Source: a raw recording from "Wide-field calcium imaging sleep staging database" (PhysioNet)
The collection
GCaMP recordings of 12 mice at 16.81 Hz, in 10 s epochs scored by the authors as wake, NREM sleep, REM sleep or artefact. The database name indicates it was made for sleep staging. This is mouse Ms4; strain, GCaMP version and the cells expressing it are not given.

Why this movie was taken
It is one recording of many, not chosen for what it shows, and may be uneventful. This minute was picked to hold a change of state if there was one; the authors scored 0-30 s as NREM and 30-60 s as REM. A single panel shows widefield calcium signal over the whole dorsal cortex, front apparently up; single cells are not resolved. Mid-grey is baseline, white +1.1%, black -1.1%, with one contrast throughout; outside the brain is black. The whole-brain mean appears to have been removed, so shared slow waves are hidden and regions can look opposed. The file has 504 frames over 0-60 s (about 0.12 s apart), each the mean of 2, enlarged 4-fold. Scale is not recorded; no regions are labelled.

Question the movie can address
Does the spatial pattern or timing of relative cortical calcium signal differ between the epochs scored NREM and REM, and if so, where and when?

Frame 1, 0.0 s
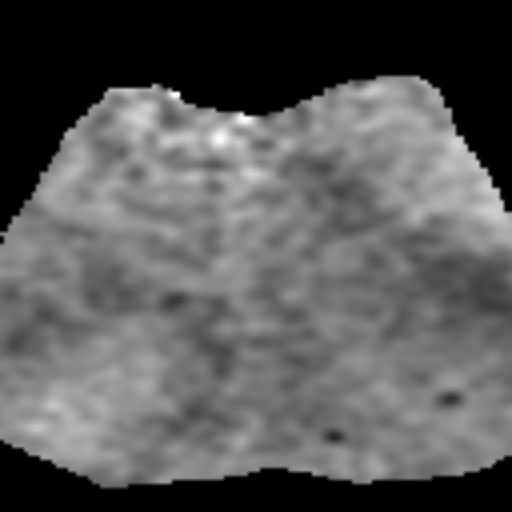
The dorsal cortex of mouse Ms4 is seen here through GCaMP, which brightens when calcium enters active cells. Each point pools many cells and their processes. Both hemispheres are in view, with frontal and motor cortex toward the front, somatosensory cortex at mid-level and probably visual and retrosplenial cortex behind. In NREM sleep, cortical and thalamic circuits normally alternate between firing and silence, and slow waves sweep across wide areas. In REM, cholinergic drive rises while noradrenergic and serotonergic neurons fall nearly silent, so slow waves fade and activity becomes more regional. The recording tests whether such a change appears across the scored boundary at 30 s. Because the shared mean appears to have been removed, a dark region is only less active than the rest, and a global slow wave would be invisible.

The authors score this moment as NREM, and the cortex shows weak, patchy differences. Relative calcium is lower in lateral mid-cortex on both sides, probably somatosensory, and in a frontal patch of the right hemisphere (if the view is unmirrored). It is slightly higher in left posterior cortex and frontolateral right cortex. The finest frontal speckles may be vessel or motion residue. One frame cannot establish sleep state.

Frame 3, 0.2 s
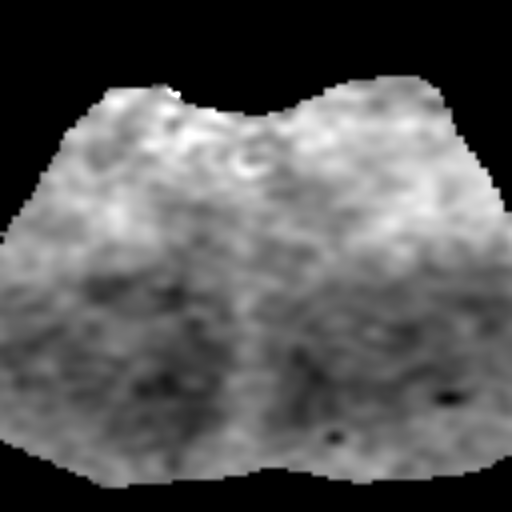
The cortex has split front from back within about 0.2 s, nearly alike in both hemispheres. By 0.1 s relative calcium had fallen in medial posterior cortex on both sides, probably retrosplenial and medial visual, while frontolateral cortex was rising. By 0.2 s most frontal and anterolateral cortex, probably motor and anterior somatosensory, was above baseline and the low zone had spread across posterior cortex, reversing the slight excess in left posterior cortex. The right frontal low patch has largely filled in.

This speed and symmetry would suit a NREM slow wave in which frontal neurons enter a firing phase ahead of posterior ones, coordinated across the midline by callosal and thalamic connections. That is a guess: with the mean removed, a frontal rise, a posterior fall or both would look the same, and no travelling front can be followed. The posterior midline strip stays near baseline, probably because the sagittal sinus covers it and masks cortical signal.

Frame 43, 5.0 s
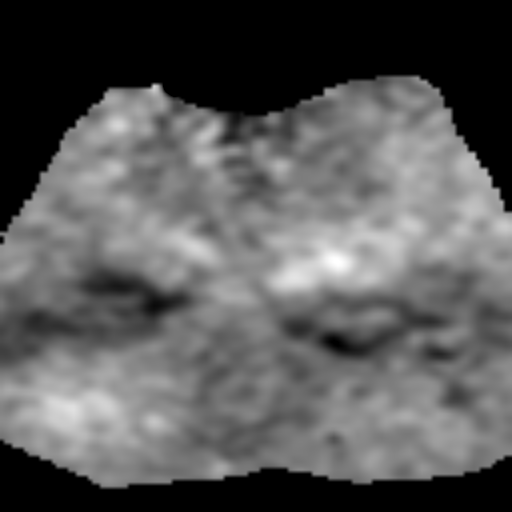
The cortex stays in one front-versus-back opposition whose strength swings about once a second and whose layout shifts. Frontal and anterolateral cortex exceeds posterior cortex throughout, peaking near 1.1, 1.8, 2.7 and 4.2 s, with a shoulder from 3.6 s. The contrast only about halves near 3.5 s instead of vanishing. It is largest at 2.7 and 4.2 s, when right anterolateral cortex averages about +0.8%. By 5.0 s that frontal excess has collapsed. Relative activity now favours a medial mid-cortical band, probably limb somatosensory cortex and stronger on the right, along with left posterolateral, probably visual, cortex. A similar mid-cortical band appeared at 1.8 s, so this pattern recurs.

This waxing and waning would fit NREM populations entering firing and silent phases at different times, with successive slow waves recruiting different areas. The peaks are 0.7 to 1.5 s apart, a plausible spacing for slow waves, but too few to establish a rhythm, and no direction of travel can be read from them. The sharp low arcs behind mid-cortex recur in place on both sides, so surface vessels or blood-volume changes probably contribute there, as they may at the frontal midline.

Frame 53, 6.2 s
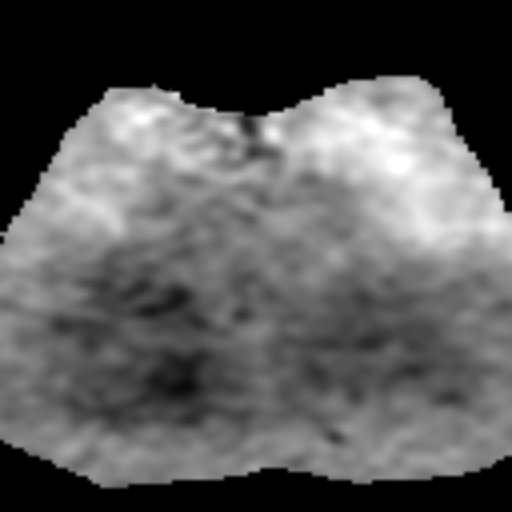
The cortex switches from one regional pattern to another. Limb somatosensory cortex stays relatively active on both sides, more strongly on the right, until about 5.5 s, while the left posterolateral excess is gone by 5.2 s. By 5.6 s the mid-cortical band has collapsed and regional differences are small. Frontolateral and anterolateral cortex then rises by 5.8 s, dips slightly, and is strong again at 6.2 s, mostly on the right, as medial posterior cortex falls on both sides, deepest on the left.

The band fades in place instead of drifting forward, and no intermediate position appears as it does so. This suggests that separate populations are recruited in succession, as local NREM slow waves could do; a shared wave removed with the mean remains possible. Blood-volume changes usually take about a second, so this switch probably reflects neuronal calcium. The right posterior arc loses most of its depth within about 0.4 s, which is fast for blood volume, but the left arc hardly changes. The arcs probably mix a fast calcium component with a slower vascular one.

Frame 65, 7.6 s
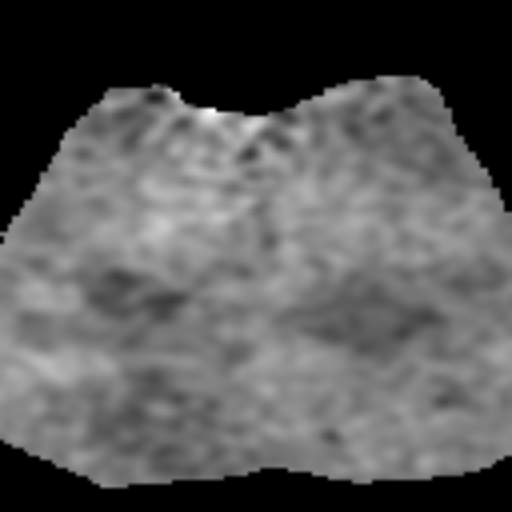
The cortex goes through another cycle of front-versus-back opposition, this time with a different set of frontal areas. Frontolateral cortex loses most of its excess by 6.4 s. Medial posterior cortex, deepest on the left at 6.2 s, recovers to slightly above baseline there while lateral posterior cortex stays low. Contrast is weak by 6.9 s, then rebuilds. By 7.4 s the relatively active zone spans medial motor and probably limb somatosensory cortex on both sides, ending sharply at a low zone over probable parietal and visual cortex. It largely collapses by 7.6 s, leaving mild paired lows and a slight left posterolateral excess.

The peaks, about 1.2 s apart, would suit successive NREM slow waves recruiting different networks, though two peaks do not establish a rhythm. Build-up takes about 0.5 s and collapse about 0.2 s, perhaps because many neurons fall silent together or posterior areas catch up; mean removal hides which. The left posterior arc persists even at 6.9 s, supporting a vessel contribution.

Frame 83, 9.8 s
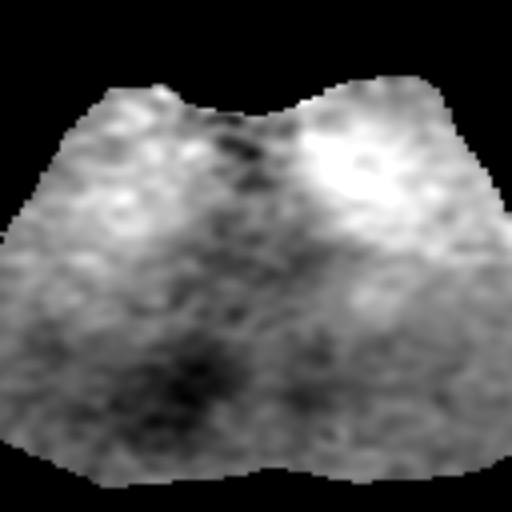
Frontal cortex builds in steps from near-uniform activity into a strong, lopsided burst, still within the epoch scored NREM. A weaker front-versus-back opposition at 8.3 s has vanished by 8.7 s. Medial frontal cortex, probably secondary motor, then makes a brief first rise at 8.8 to 8.9 s, larger on the right, which is gone by 9.1 s. Both frontal areas climb again from 9.3 s as medial posterior cortex falls. By 9.8 s part of the right anterolateral excess is beyond the +1.1% display limit, so its peak is unknown. Medial mid-cortex, probably limb somatosensory and medial motor, has dropped below baseline, and left medial posterior cortex is lowest.

On the right the medial frontal zone peaks at about 9.6 s and the lateral zone 0.1 to 0.2 s later. Activity may therefore spread laterally through local and corticocortical connections, as in a large frontal NREM slow wave, though separate recruitment is possible, the lag is only one or two frames, and mean removal deepens the lows. The low parietal bands have been fading gradually since the opening seconds, on top of the quick frontal swings; a change over several seconds at fixed sites would suit vessels.

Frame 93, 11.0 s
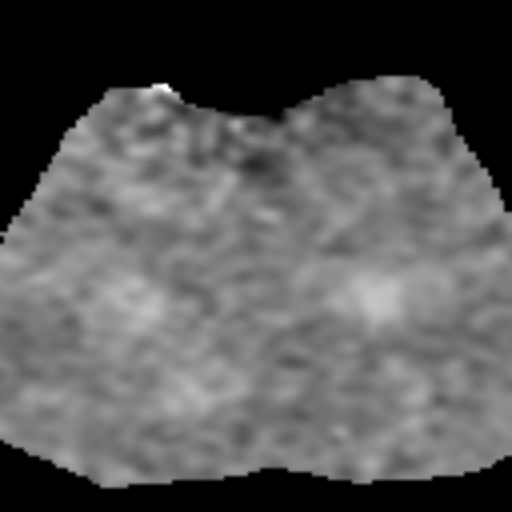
The frontal cortex fires two bursts in quick succession, both larger on the right, still within scored NREM. The 9.8 s burst fades by 10.1 s, keeping an excess along its lateral edge. Right anterolateral cortex is active again by 10.4 s and peaks at 10.7 s, where part of it saturates the display, as paired lows deepen in medial posterior cortex, probably retrosplenial and visual. By 11.0 s this contrast has gone, leaving a mild excess in probable somatosensory cortex on both sides, clearer on the right, as after the frontal collapse at 5.0 s.

Rebuilding over about 0.6 s and collapse within about 0.25 s, most of it in a single 0.12 s step, repeat the earlier asymmetry. Medial, central and lateral parts of the right frontal zone peak together this time, so this burst does not add to the hint of lateral spread. The left frontal cortex rises and falls in step with the right, with no lag resolved at 0.12 s, so the right side is stronger but does not lead; callosal or shared thalamic drive would suit that. Calcium indicators often dim slowly, so the abrupt levelling may partly reflect posterior cortex catching up; with the mean removed, a uniform map need not mean silence.

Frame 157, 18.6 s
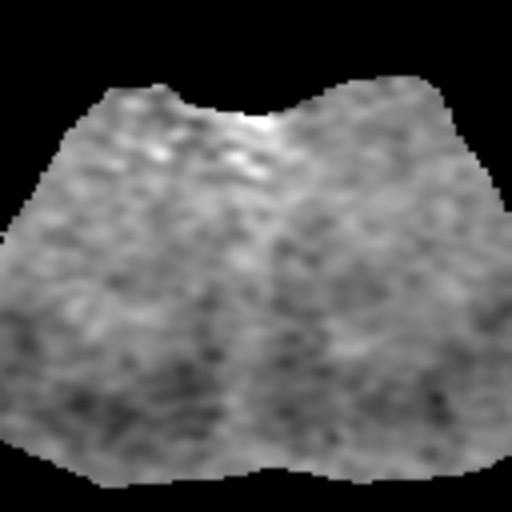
The cortex goes on flipping between front and back, but the frontal phases weaken and posterior cortex begins to take brief turns as the more active partner, still in scored NREM. Frontal peaks with paired posterior lows recur at 11.3, 12.5, 13.4 and 14.9 s, usually larger on the right; the one at 12.5 s is nearly as strong as the earlier bursts but lasts only two or three frames. At 15.7 s the pattern reverses: probable somatosensory, parietal and left medial posterior cortex rise on both sides while frontolateral cortex falls. Short reversals follow between 16.5 and 17.5 s, interrupted by frontal excess near 17.0 s. At 18.6 s only a modest frontal excess remains in front of low posterior cortex.

Intervals of about 0.5 to 1.5 s would suit successive NREM slow waves recruiting different networks. In another mouse study, NREM patterns likewise alternated between an occipital-active form and its opposite (PMC9653484). The frontal midline climbs from black to saturated between about 16.1 and 17.1 s and then stays bright through these flips, and a pale posterior midline strip follows; both probably reflect sinus blood or slight head motion, not cortical neurons.

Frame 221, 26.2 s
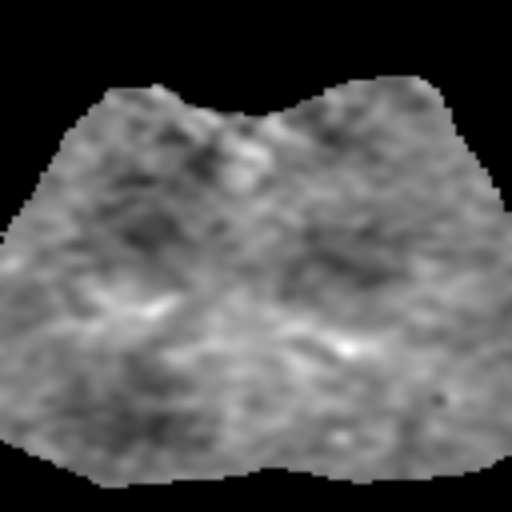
The cortex builds one more strong frontal-dominant phase and then swings to a partial reversal, still within scored NREM. At 20.0 s the left posterolateral, probably visual, cortex is briefly the more active partner without its right counterpart, and at 20.6 s parietal bands are. From 21 s medial posterior cortex is low on both sides and frontal cortex dominates, mainly on the right, with peaks at 22.3 and 23.1 s. The posterior low is deepest around 23.1 s; in right parietal cortex it still passes the display limit at 23.7 s. Left posterior cortex then rebounds for about 0.3 s around 24.1 s, and brief reversals recur at 25.0 s and from 26.0 s. By 26.2 s paired frontal and motor areas are below baseline and parietal bands are active, while left posterior cortex is low again.

These could be NREM slow waves recruiting posterior networks, or the approach to REM: in another mouse study, retrosplenial and occipital cortex became relatively active in REM, and similar patterns grew commoner during the 20 s before it (PMC9653484). Brief reversals cannot decide between these. The brightest parietal streaks recur at fixed spots, so vessels may shape them.

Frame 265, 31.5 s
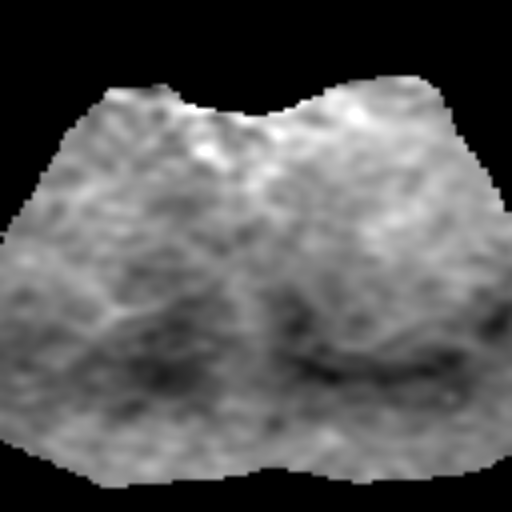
Posterior and frontal cortex trade dominance several times as the scored NREM-to-REM boundary passes. The reversal deepens at 26.4 to 26.7 s, with frontal and motor areas low on both sides, gives way to frontolateral excess near 27.6 s, and returns for about 0.3 s around 28.0 s, when left posterior cortex briefly recovers. Frontal cortex regains the excess by 28.3 s and again near 29.3 s, with medial posterior cortex low. From 30.0 to 30.9 s frontal cortex is below baseline on both sides and hindmost, probably visual, cortex is mildly active on both sides. A low band across probable parietal and anterior visual cortex is clear at 29.7 s, weaker at 30.7 s and deep at 31.5 s, when frontal cortex dominates once more, mainly on the right.

These repeated returns argue against a simple switch into REM, and nothing settles at 30 s. Alternation between posterior-active patterns and their opposite is reported within mouse NREM, with more posterior-active patterns just before REM (PMC9653484), so this could be an unstable approach to REM, though 10 s scoring cannot date the transition. The sharp right parietal line turns dark beside earlier bright streaks and persists. Arterioles dilate strongly in NREM and REM (PMC7758068), so blood volume or slight motion may contribute.

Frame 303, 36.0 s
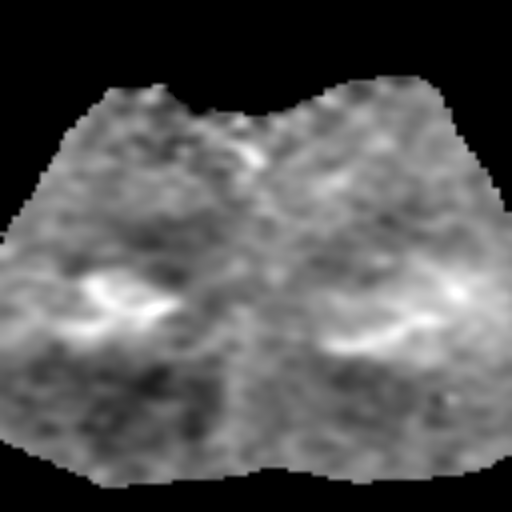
The cortex keeps a paired mid-to-posterior excess while frontal activity comes and goes, now in scored REM. Frontal dominance drops at 32.2 s, returns around 32.4 to 33.0 s, mostly in medial motor and right frontal cortex, and again at 33.8 s with low medial posterior cortex. Paired bands, probably posterior somatosensory (including whisker) or parietal cortex, rise from 33.2 s and stay above baseline for about 3 s. They persist through a right frontal burst that lasts about 0.4 s around 35.2 s and remain strong at 36.0 s, after the burst has ended. Hindmost cortex is below baseline by then, especially on the left.

The burst resembles those at 9.8 and 10.7 s, so NREM-like frontal recruitment may persist; local slow waves have also been reported in mouse REM. Sensory drive such as whisker twitching could sustain the bands, but no movement record tests this, and one calcium study found somatosensory cortex relatively more active in NREM than in REM (PMC9653484). Vessels may shape the bands' sharp streaks. The posterior activation expected of REM is not established here.

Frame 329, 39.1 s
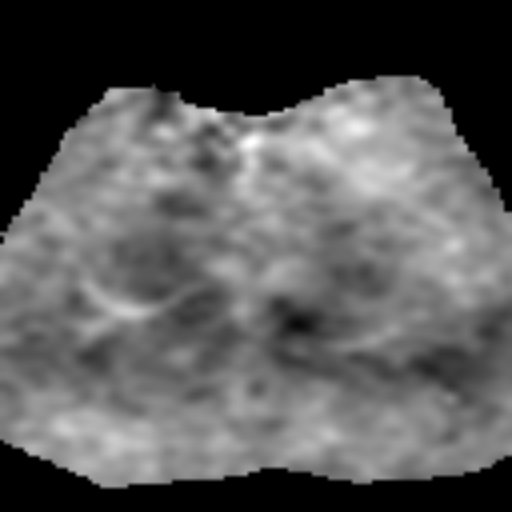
The cortex drops from a strong mid-to-posterior activation into weaker, shifting regional differences, still in scored REM. The broad bands over probable posterior somatosensory or parietal cortex lose most of their excess within about 0.3 s, by 36.4 s, as right frontal cortex briefly regains a moderate excess; paired medial areas ahead of the bands, probably limb somatosensory cortex, stay below baseline. Contrast is near zero around 37.0 s and still faint at 37.6 s. At 38.1 s right lateral somatosensory cortex is mildly active again as left posterior cortex dips, and a slight reversal follows at 38.5 s. By 39.1 s right frontal cortex has a modest excess, and the posterior split of 29.7 to 31.5 s returns: a low parietal band ahead of mildly active hindmost cortex, probably visual.

No strong frontal burst occurs in this stretch, which might fit the weakening of slow waves in REM, but NREM also had quiet stretches and mean removal hides shared activity. The thin arcs outlast the broad bands, so they probably carry a separate signal from vessels or slight motion.

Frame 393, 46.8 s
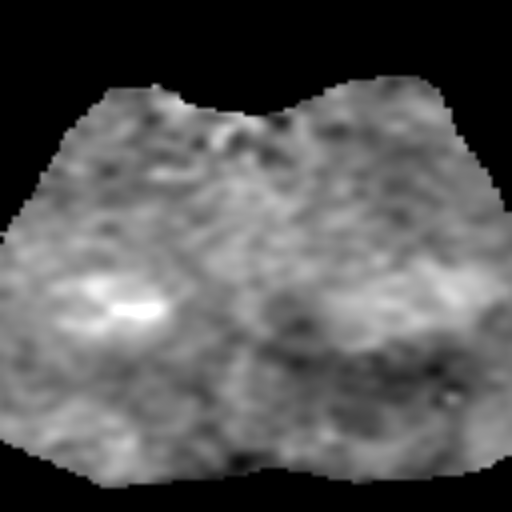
The cortex shows a first sustained posterior tilt and then settles into medial and somatosensory activity, still in scored REM. Right frontal excess ends by about 39.8 s. From then until about 41.3 s hindmost, probably visual, cortex is mildly active on both sides while frontolateral cortex falls, furthest near 40.8 s. That tilt fades, and a brief frontolateral excess, mainly right, returns at 42.0 to 42.5 s, weaker than the NREM bursts. Medial mid-cortex, probably medial motor with limb somatosensory cortex, becomes relatively active from about 40 s and stays so with little interruption to 46.8 s. From about 43.2 s bands over probable posterior somatosensory cortex join it, first broader on the right by 45.4 s; at 46.8 s part of the left one saturates.

The posterior tilt might be an early bout of REM-like occipital activity, and the longer-lasting patterns contrast with the quick NREM flips; twitches could drive the bands, but no movement record exists. The branching right parietal low persists in place while the cortex ahead changes, which suggests a slow vascular component, probably dilated vessels absorbing light, in addition to lower calcium. The left peak lies along the earlier arc, so vessels may sharpen it too.

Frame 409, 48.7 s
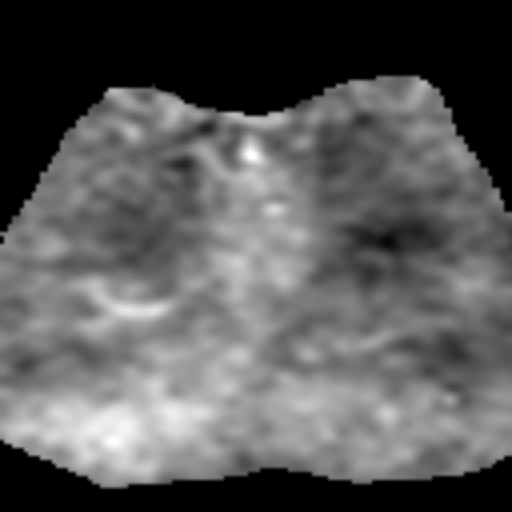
Activity shifts from somatosensory toward posterior cortex, still in scored REM. The paired bands, probably posterior somatosensory cortex, stay strong until 47.4 s. The right one then fades by about 47.9 s except at its lateral edge, and the left one by about 48.5 s, leaving thin arcs. Hindmost cortex, probably visual, rises from about 48.1 s, most steeply after 48.4 s, and by 48.7 s is broadly active with probable retrosplenial cortex, most strongly on the left. Frontolateral cortex, probably motor and anterior somatosensory, falls on both sides, deepest on the right, while medial frontal and mid-cortex stays active.

This pattern fits the retrosplenial and occipital activation with suppressed motor cortex reported in mouse REM (PMC9653484) better than earlier frames did, and its build-up over about 0.6 s contrasts with the abrupt frontal collapses in NREM. Still, brief reversals occurred in scored NREM, as at 26.7 and 28.0 s, mean removal could exaggerate either pole, and blood volume may contribute at this pace.

The broad right parietal low lifts by about half within one frame at 47.1 s and partly returns by 47.5 s, while its narrow core hardly changes. A fast, probably neuronal, change therefore seems to sit on a slower vascular one.

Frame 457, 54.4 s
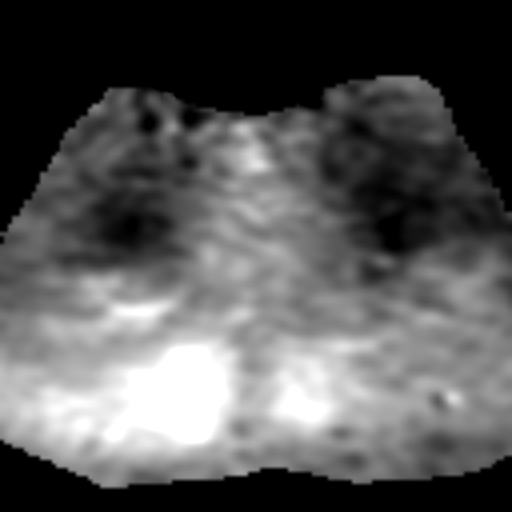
The posterior cortex is now the active partner without a break, the most persistent pattern so far in scored REM. Hindmost cortex, probably visual and retrosplenial, is already strong by 48.9 s, saturates the display on the left by 49.6 s, stays high until about 51.2 s and eases through 53.4 s without losing its excess. From about 53.7 s it surges again, and by 54.4 s it is stronger more medially and on both sides, larger on the left. Medial mid-cortex, probably limb somatosensory and medial motor, stays active until 53.6 s, then weakens as frontolateral cortex falls steeply, deepest on the right. Low lateral bands ahead of the posterior zone are deepest around 50.6 to 51.8 s and gone by 53.4 s.

This strengthens the case for the retrosplenial and occipital activation reported in mouse REM (PMC9653484), though it appears some 18 s after the scored boundary. The two peaks might be phasic surges on a sustained drive, since no reversal interrupts them. Mean removal exaggerates the opposition. Arterioles can go on dilating for tens of seconds into REM (PMC7758068), so slow blood-volume change could contribute to the sustained part.

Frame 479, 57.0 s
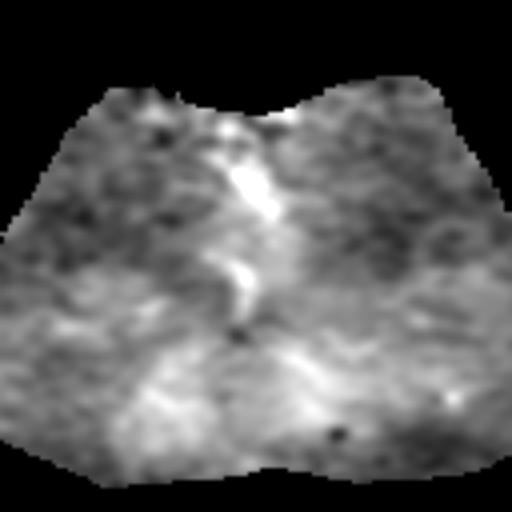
The posterior surge peaks and then relaxes, with posterior cortex still the active partner in scored REM. The opposition is the strongest of the recording at about 54.5 s, when frontolateral cortex is lowest on both sides, deepest on the right, and left medial hindmost cortex is saturated. It weakens by about a third by 55.2 s. Medial hindmost cortex, probably visual and retrosplenial, partly rebounds at 55.7 s, becomes nearly matched across hemispheres by 56.4 s and is only moderately active at 57.0 s. Left lateral hindmost cortex falls below baseline by then, so the active zone narrows toward the midline. No frontal burst returns. This could be phasic activity waning on a sustained REM posterior drive, with the left-right difference belonging to the surge more than to the state; mean removal again hides which pole changed.

Medial mid-cortex regains a mild excess from 55.7 s. Over it, narrow curved streaks sharpen near the midline and the front one saturates by 57.0 s. Their branching, unmirrored form suggests surface veins or the sagittal sinus. Their growth over about 1.3 s would suit changing blood volume, with less absorption brightening the signal, though slight motion is possible. A similar fine line in right posterior cortex suggests that vessels also shape part of the remaining posterior signal.

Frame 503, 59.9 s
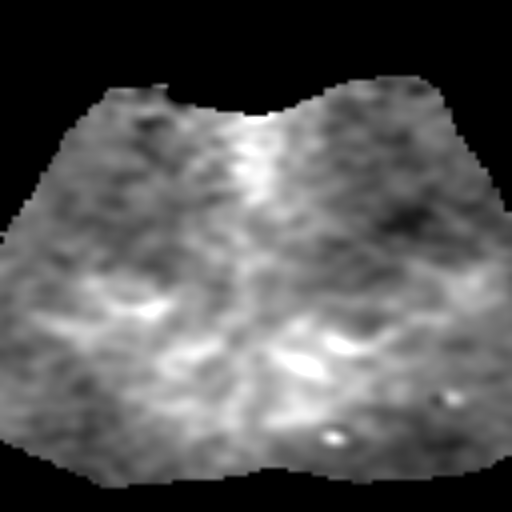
The cortex ends the minute still posterior-weighted, in scored REM, but the active zone moves forward. The left hindmost, probably visual, excess shrinks by 58.0 s and lateral hindmost cortex stays low, while a probable posterior somatosensory or parietal band ahead of it on the left strengthens and largely persists. Activity near right retrosplenial or parietal cortex sharpens by 59.4 s. Frontolateral cortex stays low, usually deeper on the right, and no frontal burst appears. Sustained REM drive may be shifting among posterior networks, though vessels probably sharpen the streaks.

The frontal midline signal stays saturated until about 58.9 s, then fades, straightening from its curved form. This fits sagittal sinus blood or slight motion better than medial frontal neurons.

Overall, strong frontal bursts thin out after about 15 s, still in scored NREM, with one isolated return at 35.2 s, whereas posterior dominance becomes continuous only from about 48 s. The loss of frontal bursts and the posterior takeover are therefore separate steps, and neither falls at 30 s. One transition with the mean removed cannot show that REM caused either.

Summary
The dorsal cortex works as linked regional networks whose calcium rises and falls within fractions of a second. The two frontal areas move together with no lag resolved at 0.12 s, probably through callosal and thalamic connections. With the shared mean removed, only regional imbalance is visible. From 0 to about 15 s, scored NREM, frontal and anterolateral cortex repeatedly became more active than medial posterior cortex and then lost that excess. The strongest bursts, at 9.8 and 10.7 s, were larger on the right and suit local slow waves. From about 15 s, still in scored NREM, frontal excess weakened and brief reversals became frequent, as at 15.7, 24.2, 26.7 and 28.0 s.

Frontal dominance returned at 31.5 s, with one right frontal burst at 35.2 s. Probable posterior somatosensory or parietal bands were active from 33 to 36 s and from about 43 to 48 s, and hindmost cortex was mildly active at 40 to 41 s. From about 48 s visual and retrosplenial areas dominated without a break, most at 54.5 s, and frontolateral cortex fell. By 59.9 s the excess lay mainly in medial posterior and parietal cortex, with lateral hindmost cortex lower.

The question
Yes for late scored REM, but not at the scored boundary. Frontal exceeded posterior signal by 0.55% on average at 0 to 15 s, 0.19% at 15 to 30 s and 0.27% at 30 to 45 s, then fell below it by 0.60% at 45 to 60 s. Posterior cortex led in 17% of NREM frames, 15% at 30 to 45 s and 83% at 45 to 60 s. Timing changed too: leads that changed hands within about a second, most often at 15 to 30 s, gave way to a posterior lead lasting over 12 s, with smaller fast swings after 40 s. Early scored REM thus resembled late NREM. Three other NREM-to-REM recordings from the collection, one from this mouse and two from other mice, also moved toward posterior dominance after the boundary, mostly 10 to 20 s late, although one of them was already posterior-weighted in NREM. This fits the occipital and retrosplenial activity reported in mouse REM (PMC9653484). Mean removal, possible blood or motion signals and 10 s scoring still prevent attributing the whole difference to REM.

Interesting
1. Frontal signal fluctuated about 1.6 to 1.7 times more on the right, and this held in three other recordings of this mouse, including mostly awake and REM-to-wake ones, but not in two other mice. The asymmetry therefore probably belongs to this animal or its preparation, such as uneven expression, illumination or window, and not to a NREM circuit. Confidence is high that it is not specific to NREM, low for its cause. Only the 9.8 s burst showed a medial-to-lateral lag, of one or two frames. Calibrated illumination and bilateral electrodes would test this.

2. Posterior dominance settled about 18 s after the scored boundary, with surges at 49 to 51 s and 54.5 s, after brief posterior leads in NREM. REM might recruit posterior cortex gradually, with phasic surges on sustained drive. Arterioles also dilate over tens of seconds in REM (PMC7758068), so blood volume could add to the slow part. Confidence is moderate that the late build-up recurs, low for its cause. Aligning many transitions to continuous EEG, EMG and eye movements would test it.

3. Narrow parietal streaks changed sign at fixed sites, low in the first seconds and bright at 26.2, 46.8 and 59.9 s. The same fine pattern recurs in place in three other recordings of this mouse but not in two other mice, so surface vessels probably shape it, on top of broader cortical bands that change faster. Confidence is moderate. Haemoglobin reflectance and a calcium-insensitive fluorophore would separate these.

